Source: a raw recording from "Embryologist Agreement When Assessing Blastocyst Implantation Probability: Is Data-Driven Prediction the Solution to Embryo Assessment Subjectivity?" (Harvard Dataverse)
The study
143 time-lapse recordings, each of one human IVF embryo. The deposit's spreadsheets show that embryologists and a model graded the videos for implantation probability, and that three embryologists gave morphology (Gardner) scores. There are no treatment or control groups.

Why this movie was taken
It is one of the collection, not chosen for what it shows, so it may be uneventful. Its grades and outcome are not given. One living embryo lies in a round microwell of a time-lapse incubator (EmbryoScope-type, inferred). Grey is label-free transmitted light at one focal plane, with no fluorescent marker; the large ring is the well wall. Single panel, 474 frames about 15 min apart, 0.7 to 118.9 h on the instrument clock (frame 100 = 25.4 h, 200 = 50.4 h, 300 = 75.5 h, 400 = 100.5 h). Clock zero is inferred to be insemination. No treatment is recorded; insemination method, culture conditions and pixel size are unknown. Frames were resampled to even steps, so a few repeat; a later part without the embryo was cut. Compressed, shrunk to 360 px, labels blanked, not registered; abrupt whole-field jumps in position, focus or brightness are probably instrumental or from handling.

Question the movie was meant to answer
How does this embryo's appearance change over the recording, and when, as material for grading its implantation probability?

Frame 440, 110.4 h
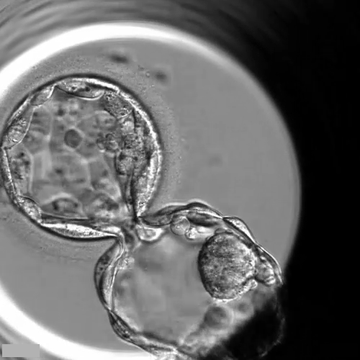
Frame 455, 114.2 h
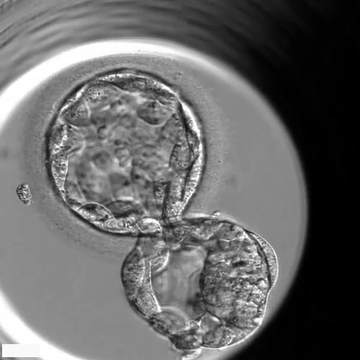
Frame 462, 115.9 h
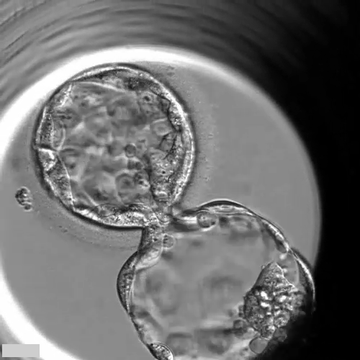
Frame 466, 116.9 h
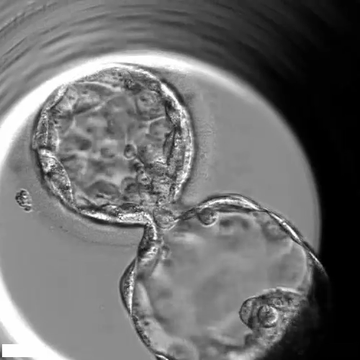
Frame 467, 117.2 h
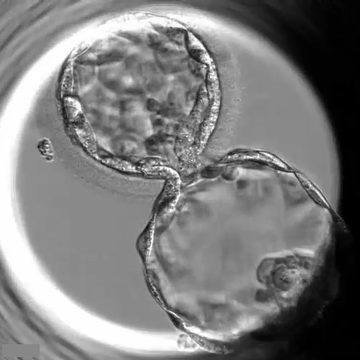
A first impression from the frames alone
One half of a single blastocyst collapses while the other half stays inflated. Seen: the outer sac is wide at 113.2 h, almost without a cavity at 113.4 h, and reopening by 113.7 h, while trophectoderm inside the zona stays pressed to the coat. Known: spontaneous blastocyst collapse is common, but it is usually described for one shared cavity. Inference: cells packed in the neck limit flow, so the embryo holds two partly independent hydraulic compartments. The leak or contraction would then be local to the sac. The rigid zona could also hold trophectoderm in place by adhesion even if pressure fell there.

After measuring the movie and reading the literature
Hatched half of an embryo deflates alone
A human embryo squeezing through a small hole in its shell suddenly lost the fluid in the part outside while the part inside stayed open; this one-sided collapse has already been counted in mouse embryos and noted in human videos.

What cannot be tested here comes first: no tracer, stain, pressure reading or second focal plane exists, so why the sac collapsed and how tight the neck is remain inferences. The claim covers one event in the one two-cavity embryo among four movies opened.

The embryo hatches through a narrow gap in a zona that has not thinned much. A slit-like breach is visible from 68.4 h (movie sheets; still present), probably assisted hatching, though no treatment is recorded. By 110 h it is a figure of eight: a cavity inside the zona, a larger thin-walled sac outside with a compact, inner-cell-mass-like clump, and a cell-lined neck.

The observation holds. Between 113.2 and 113.4 h the sac turns from a wide cavity to a blebbed solid mass, losing at least 54% of its projected area; the inflated sac ran out of frame, so the true loss is larger. A slit cavity is back at 113.7 h and re-expansion takes about two hours more. The zona part keeps an open lumen with trophectoderm on the zona. Splicing, brightness change or single-plane projection would not shrink and refill the whole outline. A single plane could, however, hide a small loss in the zona part.

The interpretation is partly supported. Local fluid loss with slowed drainage through the neck is the simplest reading. With free equalisation I would expect inner cells to round up and leave the zona, as on one side of CHNM_457 when its single cavity collapses. That zona was thin and stretched, so adhesion here stays possible. Complete independence is not shown. The hand-outlined lumen is about 7% smaller after collapse, and the fitted zona radius drops from 80.4 to 78.6 px for one frame. I cannot call that a pressure signal: the embryo moved about 25 px, the zona coat changed from bright to dark, sector fits differ by up to 2 px afterward, and the same method failed on the CHNM_457 control. An earlier possible collapse gave no readable repeat.

The phenomenon is not new. PMC5383253 defined 'outside collapse' in eight-shaped hatching mouse blastocysts, found it in 64 of 74 with inside collapse in none, described collapse and re-expansion within half an hour, and noted it in human recordings. Its proposed flow from inside to outside implies a connected neck. The source record does not mention the event; the paper could not be found.

Useful next: multi-plane measurement of the zona part over several outside collapses. A reproducible dip would indicate neck coupling; a flat trace would support isolation.

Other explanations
(a) Freely shared pressure, with adhesion to the zona holding the inner trophectoderm: about 0.15. FOR: the small radius and lumen decreases; the zona is thick. AGAINST: inner cells stayed flattened, whereas in CHNM_457 shared-cavity collapse made cells round up and leave the zona on one side. That zona was thinner and stretched, and it is one embryo, so the comparison is weak.
(b) Sac contraction driving its fluid into the zona part: about 0.05. AGAINST: the zona part did not swell.
(c) Fully sealed neck, two separate cavities: about 0.08. The radius dip speaks weakly against it.
(d) Focus, tilt or field shift imitating the collapse: below 0.02, since the whole sac outline shrinks and then refills over many frames. For the 2% radius dip it is a leading rival: the embryo moved about 25 px and the zona coat changed brightness at the same step.

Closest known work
PMC5383253 (opened), nearest: mouse eight-shaped hatching, 5-min time-lapse. Same: two blastocoels divided by the zona; 'outside collapse' defined as at least 50% loss of outside area; 64/74 embryos, median 2 events, inside collapse 0/74. Its Fig 8 caption describes expanded, collapsed and re-expanded states within 29 min. It suggests inside fluid flows to the unrestrained outside part and says human recordings (Kirkegaard 2013, not opened) confirm the behaviour. Differs: mouse; no measurement of zona-part size through a collapse and no flow test in the neck in the passages read. Left as new: only another human example plus an unresolved zona radius dip.
PMC4682972 (passages opened): mouse eight-shaped hatching with two blastocoels and double inner cell masses; returned passages do not treat collapse.
PMC10546075 (passages opened): meta-analysis of human spontaneous collapse; returned passages have no one-sided category.
PMC6993169 (abstract only): whole-blastocyst collapse, over 50% volume loss.

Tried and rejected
Hough circle fit to the zona too noisy (72-86 px), replaced by ring fits. Well-wall scale control unstable. Positive control for the ring fit on the CHNM_457 collapse failed: radii scattered from 82 to 124 px with one at 400, so the method is not validated on a known zona recoil and neither the dip nor its absence is firm. At the earlier possible collapse, radius was 82.3 px at 419 and 82.6 at 422; 420-421 lie against the bright wall, so no repeat of the dip was found and none is excluded. Ring fits after about 463 are unreliable.

